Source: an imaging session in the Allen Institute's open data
# Many inhibitory cells at the top of visual cortex fade as a film repeats

Just under the surface of one mouse's visual cortex, an inhibitory neuron stayed busy through 26 minutes of ever-changing film. Then one 81-second film began to loop. The cell answered the first showing at full strength and the second more weakly. By the tenth it was mostly quiet. When different footage finally arrived, it returned to its old level, although the mouse was running just as much as before.

That cell was an extreme case of something that about one in seven of the recorded inhibitory cells did strongly, most of them near the surface. A smaller set, scattered through all depths, did the opposite and grew more active with repetition. The majority changed less and went on reporting the pictures and the animal's running. Within minutes, and without any reward, repetition changed which cells were active in this inhibitory network while moving its average signal by only a few percent.

## The circuit and the experiment

Inhibitory interneurons in primary visual cortex divide their work by target. Parvalbumin cells inhibit the cell bodies of excitatory neurons, and somatostatin cells inhibit their dendrites. Cells containing vasoactive intestinal peptide (VIP) mainly inhibit other interneurons. Layer 1, the outermost sheet, has its own interneurons, many marked by the gene NDNF. They sit among the tips of excitatory dendrites, where feedback from other brain areas arrives.

In this five-month-old female mouse, inhibitory cells of all classes carried the calcium indicator jGCaMP8s, which brightens when a cell fires. The classes cannot be told apart in the recording, so every cell-type name given to a group below is a guess. The microscope followed 567 cell bodies about 9.5 times a second in eight planes, each 400 µm wide, from 34 to 296 µm deep. This spans roughly layer 1 and layers 2/3. A cell's "signal" means its fluorescence after allowing for the glow of surrounding fibres. It still includes some steady background, and percentage changes in signal are not percentage changes in firing rate.

The head-fixed mouse stood on a disc and had no task. She saw 26 minutes of non-repeating footage, then one film 20 times over 27 minutes, then another 24 minutes of non-repeating footage. "Fresh" here means not shown elsewhere in this session; her earlier experience is unknown. Film times allow for a two-second blank lead-in.

## Upper cells rebound when the loop ends

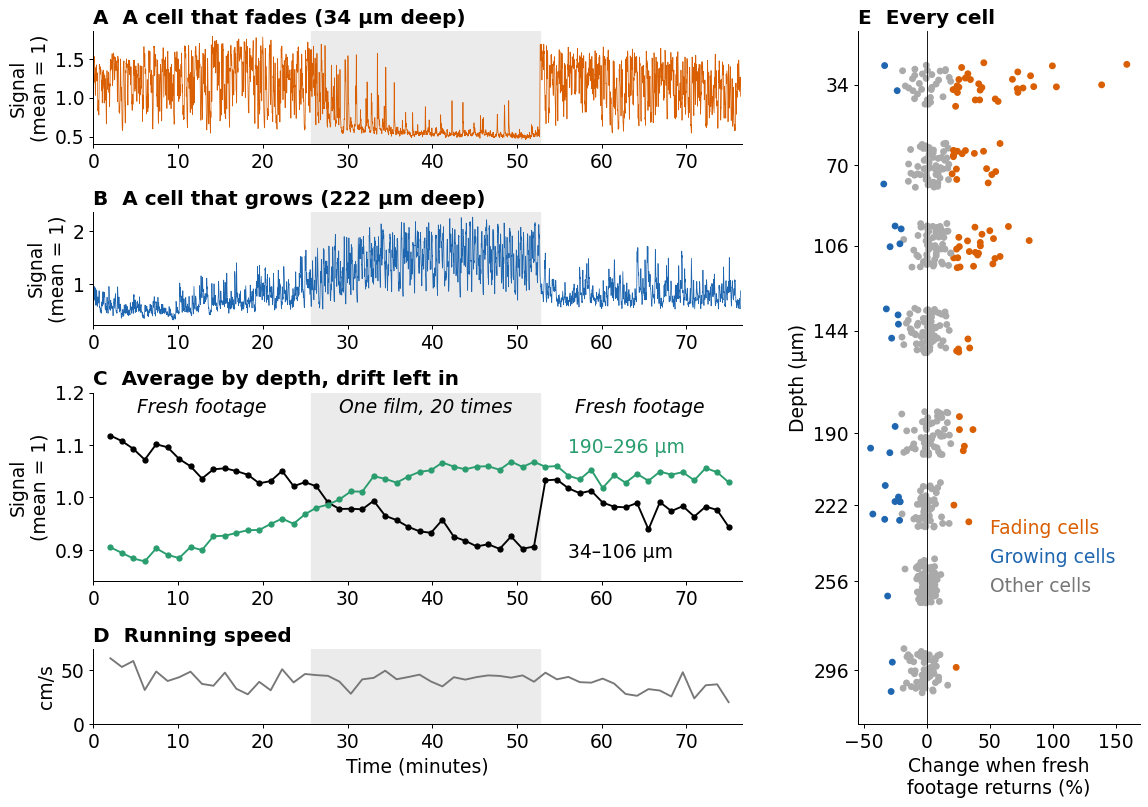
The clearest event of the session was the end of the loop. Panels A and B show two strong examples. The 224 cells in the upper three planes, 34 to 106 µm deep, raised their average signal by 13% between the five minutes before the switch and the five minutes after it (panel C). The same comparison at 34 other points in the session never gave a rise above 1%. The 260 cells at 190 µm and deeper changed by −1%. Within two seconds of the switch, the upper cells stood higher than at the matching moment of any of the previous six showings.

In all, 82 cells rebounded by more than 20%, against an average of six, and at most 25, at those other points. I call them fading cells, for what they had done during the loop. They made up 46% of the cells in the shallowest plane, 31% across the upper three planes and 3% in the deeper four (panel E). Their median rebound was 37%.

The looped film was not simply a weak stimulus for the upper cells. On its first showing, their signal was within 1% of its level during the preceding footage. Nor did running explain the rebound. Speed averaged 43 cm/s on both sides of the switch (panel D), and the rebound was 12% during fast running and 13% during pauses. The surrounding fibres brightened too, but gained only about an eighth as much light as the cell bodies.

Slow drift is a more serious rival. Half of all cells brightened or dimmed by more than a factor of 1.5 over the session, probably because the focus crept. The long opposing slopes in panel C therefore cannot be taken as biology. But creep does not produce a sudden step at a change of film. Upper cells that had been brightening before the loop rebounded about as often as those that had been dimming, 33% against 31%.

The likely explanation is habituation tied to the repeated material. General fatigue fits poorly, because the cells recovered without any rest from visual stimulation.

## The change begins by the second showing

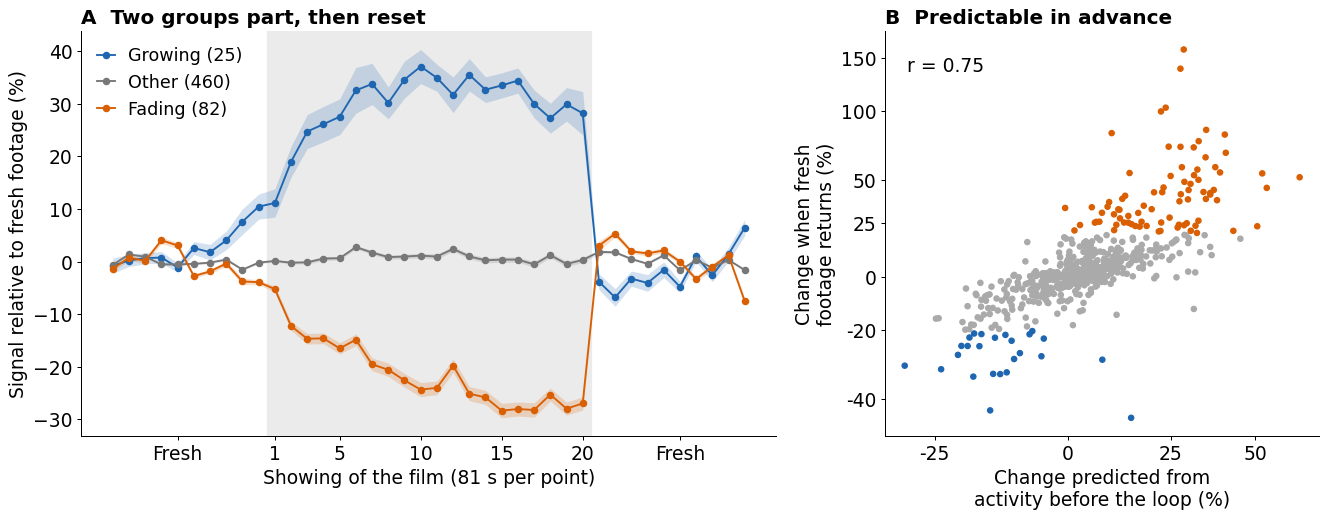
Twenty-five cells moved the other way, losing more than 20% of their signal when fresh footage returned. About four did so at other points in the session, and never more than ten. Unlike the fading cells, these growing cells had no clear preferred depth. They made up 3% of the upper cells and 5% of the deeper ones.

Panel A follows both groups relative to the level expected from the fresh footage on either side, which allows for slow drift. The fading cells stood 5% below that level on the first showing, 12% below on the second and 27% below over the last four. The growing cells stood 11% above it on the first showing, 19% above on the second and 33% above on the sixth. After that they levelled off, while the fading cells kept sinking until about the fifteenth showing. The groups had already begun to part during the opening footage, and about a third of the growing cells' rise came before anything repeated.

The gap between the groups widened more from the first showing to the second than between any later pair of showings. Without any allowance for drift, 70 of the 82 fading cells fell on that step and 23 of the 25 growing cells rose. One stretch of fresh footage moved them about as far, but here the pictures were identical and running speed was nearly the same. Because the groups were defined by the end of the loop, this early change is separate evidence. It suggests that a single viewing leaves a trace that survives 81 seconds of other scenes. Lasting changes at the synapses a scene activates could hold such a trace, either here or in an area that feeds this one.

The remaining 460 cells stayed, on average, within 3% of their expected level. That average hides smaller changes in both directions: about a hundred of them moved by more than 10% when the loop ended, twice the usual number. All 567 together ended the loop only 2 to 3% low. A measurement that pooled every inhibitory cell would have missed most of the effect.

## The fading cells were a group before anything repeated

The cells that would later fade already rose and fell together during the opening footage. Pairs of them had a mean correlation of 0.33, where 1 means identical fluctuations and 0 means unrelated ones. The average pair of cells reached 0.21, and pairs made of one future fading cell and one future growing cell only 0.04.

A cell's pattern of partners during that opening period predicted how it would respond to the end of the loop, about half an hour later (panel B above). Predicted and measured changes correlated at 0.75, with each plane predicted from a rule learned on the other seven. Depth alone reached 0.37. Among cells at the same depth the prediction still reached 0.72, whereas shuffled cells never exceeded 0.13. Cells picked by this prediction alone showed the same gradual fading and growth.

The fading cells also shared fluctuations that neither the film nor running explained. These correlated at 0.25 between fading cells, against 0.12 between other upper cells and 0.09 across the remaining majority. The figure was still 0.23 for fading cells in different planes and more than 100 µm apart sideways, so it does not come from overlapping images. The growing cells were more loosely tied, at about 0.07.

Sensitivity to repetition thus seems to follow a cell's standing place in the circuit, probably its type and its inputs. The fading cells behave like a network with a common drive. Neither group is sharply bounded. They are the two ends of a continuous spread, and the 20% cut is a convenience.

## Gains and losses fall on the same scenes

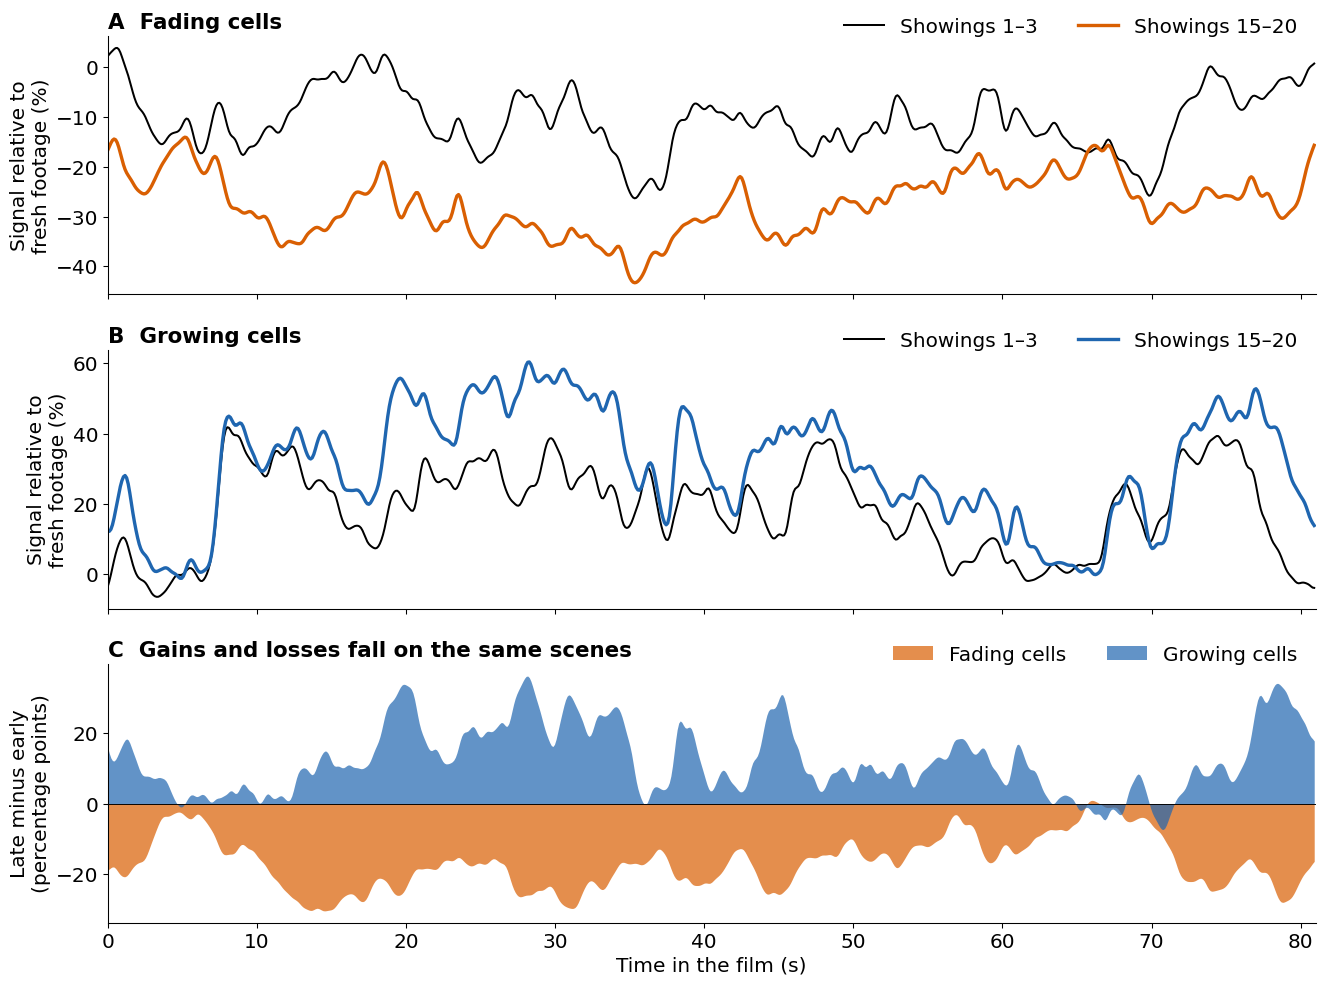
Repetition did not turn the fading cells down evenly. Between the first three showings and the last six, they lost close to 30 percentage points in some scenes. Around 5 seconds and 66 seconds into the film they lost almost nothing. In those two spared stretches the growing cells were at their quietest and gained almost nothing.

Across the film, the losses of one group tracked the gains of the other with a correlation of −0.60. No artificial time shift between the two gave a match as strong. The relation held after allowing for running and for how strongly each scene had driven the cells at first. The match was not perfect: at 10 to 15 seconds the fading cells lost a great deal while the growing cells gained little. Overall, the two groups began with unrelated time courses, correlated at −0.03, and ended as rough mirror images, at −0.63.

They also opposed each other from one showing to the next. When the growing cells were unusually active for a given scene, the fading cells tended to be unusually quiet, with a correlation of −0.38. Random groups drawn from the same depths gave about +0.68. This opposition was largely hidden by what both groups share. With running left in, the correlation was +0.09, and with the glow of surrounding fibres left in it was −0.12.

Inhibition of the fading cells by the growing cells would produce this pattern, and would explain why scenes that leave the growing cells quiet are spared. So would the reverse connection, or a third input that pushes the two groups apart. The recording cannot choose among these. The fading cells also went on declining after the growing cells had levelled off, so the recorded growing cells are unlikely to be the whole cause.

## Sprints lift nearly the whole network

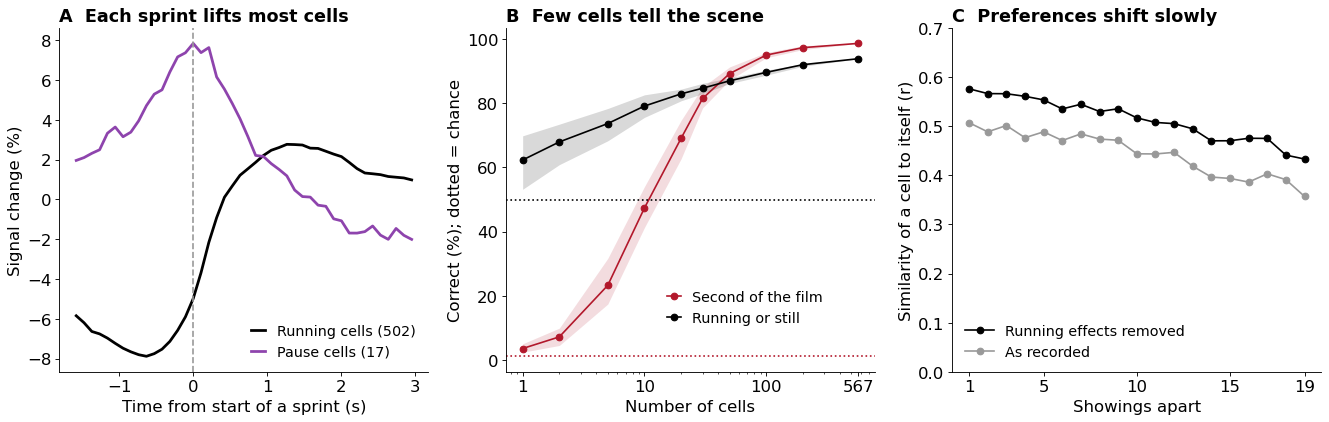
This mouse ran for 69% of the session, in a restless stop-and-go rhythm. A typical sprint lasted 3.7 seconds and a typical pause 2.2 seconds. She paused nearly 600 times and never for more than 15 seconds, so "still" here means a brief halt rather than rest.

For the same moment in the film, 502 cells, or 89%, were more active when she ran. Only 17 were reliably less active, and these climbed during a pause and fell once the sprint began (panel A). Running added about 8% to the median cell's signal, and most of that effect was present at roughly half her top speeds. The population began to rise a few tenths of a second before she reached running speed, and overall it trailed speed by about 0.2 seconds.

Movement of the brain is an unlikely cause. A shift in focus should brighten some cells and dim others, yet cells drifting into focus and cells drifting out of it rose about equally with running. A cell's sensitivity to running was at most weakly related to its rebound after the loop, with a correlation of about −0.1. The fading cells are therefore not simply the cells most moved by running.

Running accounted for more than half of the variability that cells shared. Departures from the usual film response correlated at 0.20 between the average pair, and at 0.08 once running was allowed for. What remained fell only gently with distance, from 0.10 between near neighbours to 0.07 across the field.

Other work shows that running recruits VIP, somatostatin and parvalbumin cells alike during visual stimulation (Pakan and colleagues, eLife, 2016). It also shows that an interneuron's dependence on brain state goes with its receptors for acetylcholine (Bugeon and colleagues, Nature, 2022). A broadcast signal of that kind, together with stronger local excitation, probably underlies the lift seen here.

## A few dozen cells identify the scene

Despite all the running, the film was the stronger influence. All but one of the 567 cells followed it more consistently than chance. In the median cell, the film predicted 43% of the fluctuation within a held-out showing, while running alone predicted 9%. A cell's time course on two showings typically correlated at 0.46, and at 0.43 after removing everything it shared with the surrounding fibres.

The cells differed enough from one another to act as a detailed record of the film (panel B). Ten randomly chosen cells identified which of the 81 seconds was on screen 47% of the time, against a chance level of 1.2%. Thirty cells reached 81%, a hundred reached 95% and the whole population reached 99%. The population's average signal alone managed 3%, and running speed alone performed at chance. The information therefore lies in which cells are active. Twenty deeper cells did better than twenty upper cells, 77% against 63%.

Telling running from stillness, where chance is 50%, was 79% correct with ten cells and 94% with all of them. Added cells helped less here, as expected when most carry the same message. For the film, each interneuron probably samples a somewhat different set of excitatory and thalamic inputs, so each adds something new. The surrounding inhibitory fibres carried much of this information too: twenty patches of them scored 61%, against 69% for twenty cell bodies.

## Preferences shift, but the film stays readable

Apart from changes in overall level, cells slowly altered which moments of the film they favoured (panel C). The median cell's time course correlated at 0.51 between consecutive showings and at 0.36 between the first and the last. Allowing for running raised both values but left the decline intact. Cells whose brightness stayed steady shifted about as much as the rest, which argues against focus drift as the main cause.

The shift was nearly universal and usually modest. In 99% of cells, early and late responses resembled each other less than responses from the same period did, but only 3% lost more than half of that resemblance. With each cell's level and range equalised across showings, patterns from the first five still identified 90% of the seconds in the last five. Patterns from the five showings just before them identified 99%.

Film responses of inhibitory cells are known to drift over weeks (Marks and Goard, Nature Communications, 2021). The change here took less than half an hour. Part of it is probably the scene-by-scene habituation described above, although a slow change in gaze could contribute.

## What the circuit may be doing

Other experiments suggest names for the two groups. VIP cells in visual cortex are driven by novel images and suppressed by familiar ones (Garrett and colleagues, eLife, 2020). Somatostatin cells in layer 4 become more active as a grating grows familiar over days (Hayden and colleagues, Journal of Neuroscience, 2021). VIP and somatostatin cells inhibit each other (Millman and colleagues, eLife, 2020). In auditory cortex, somatostatin cells also inhibit the NDNF cells of layer 1, whose responses weaken when a sound is repeated without predicting anything (Abs and colleagues, Neuron, 2018).

My guess is that the fading cells are a mixture of layer 1 cells and shallow VIP cells, and that the growing cells include somatostatin cells. If so, a familiar scene would hand control of excitatory dendrites from one set of inhibitors to another, and a fresh scene would hand it back. Hayden and colleagues also found that layer 4 parvalbumin cells weakened with familiarity. The deeper planes here showed no average fading, but they lie mostly above that layer and mix classes whose changes could cancel.

This is one mouse, one looped film and one return to fresh footage. No pupil record was available, so a gradual loss of interest and a renewal of attention could be the route by which repetition reaches these cells, even at constant running speed. The film was not shown again after the loop, so the lifetime of the trace is unknown. What the session does show is that an inhibitory network can keep a precise account of the current scene while a predictable minority of its cells, concentrated near the surface, fades as the same film repeats.

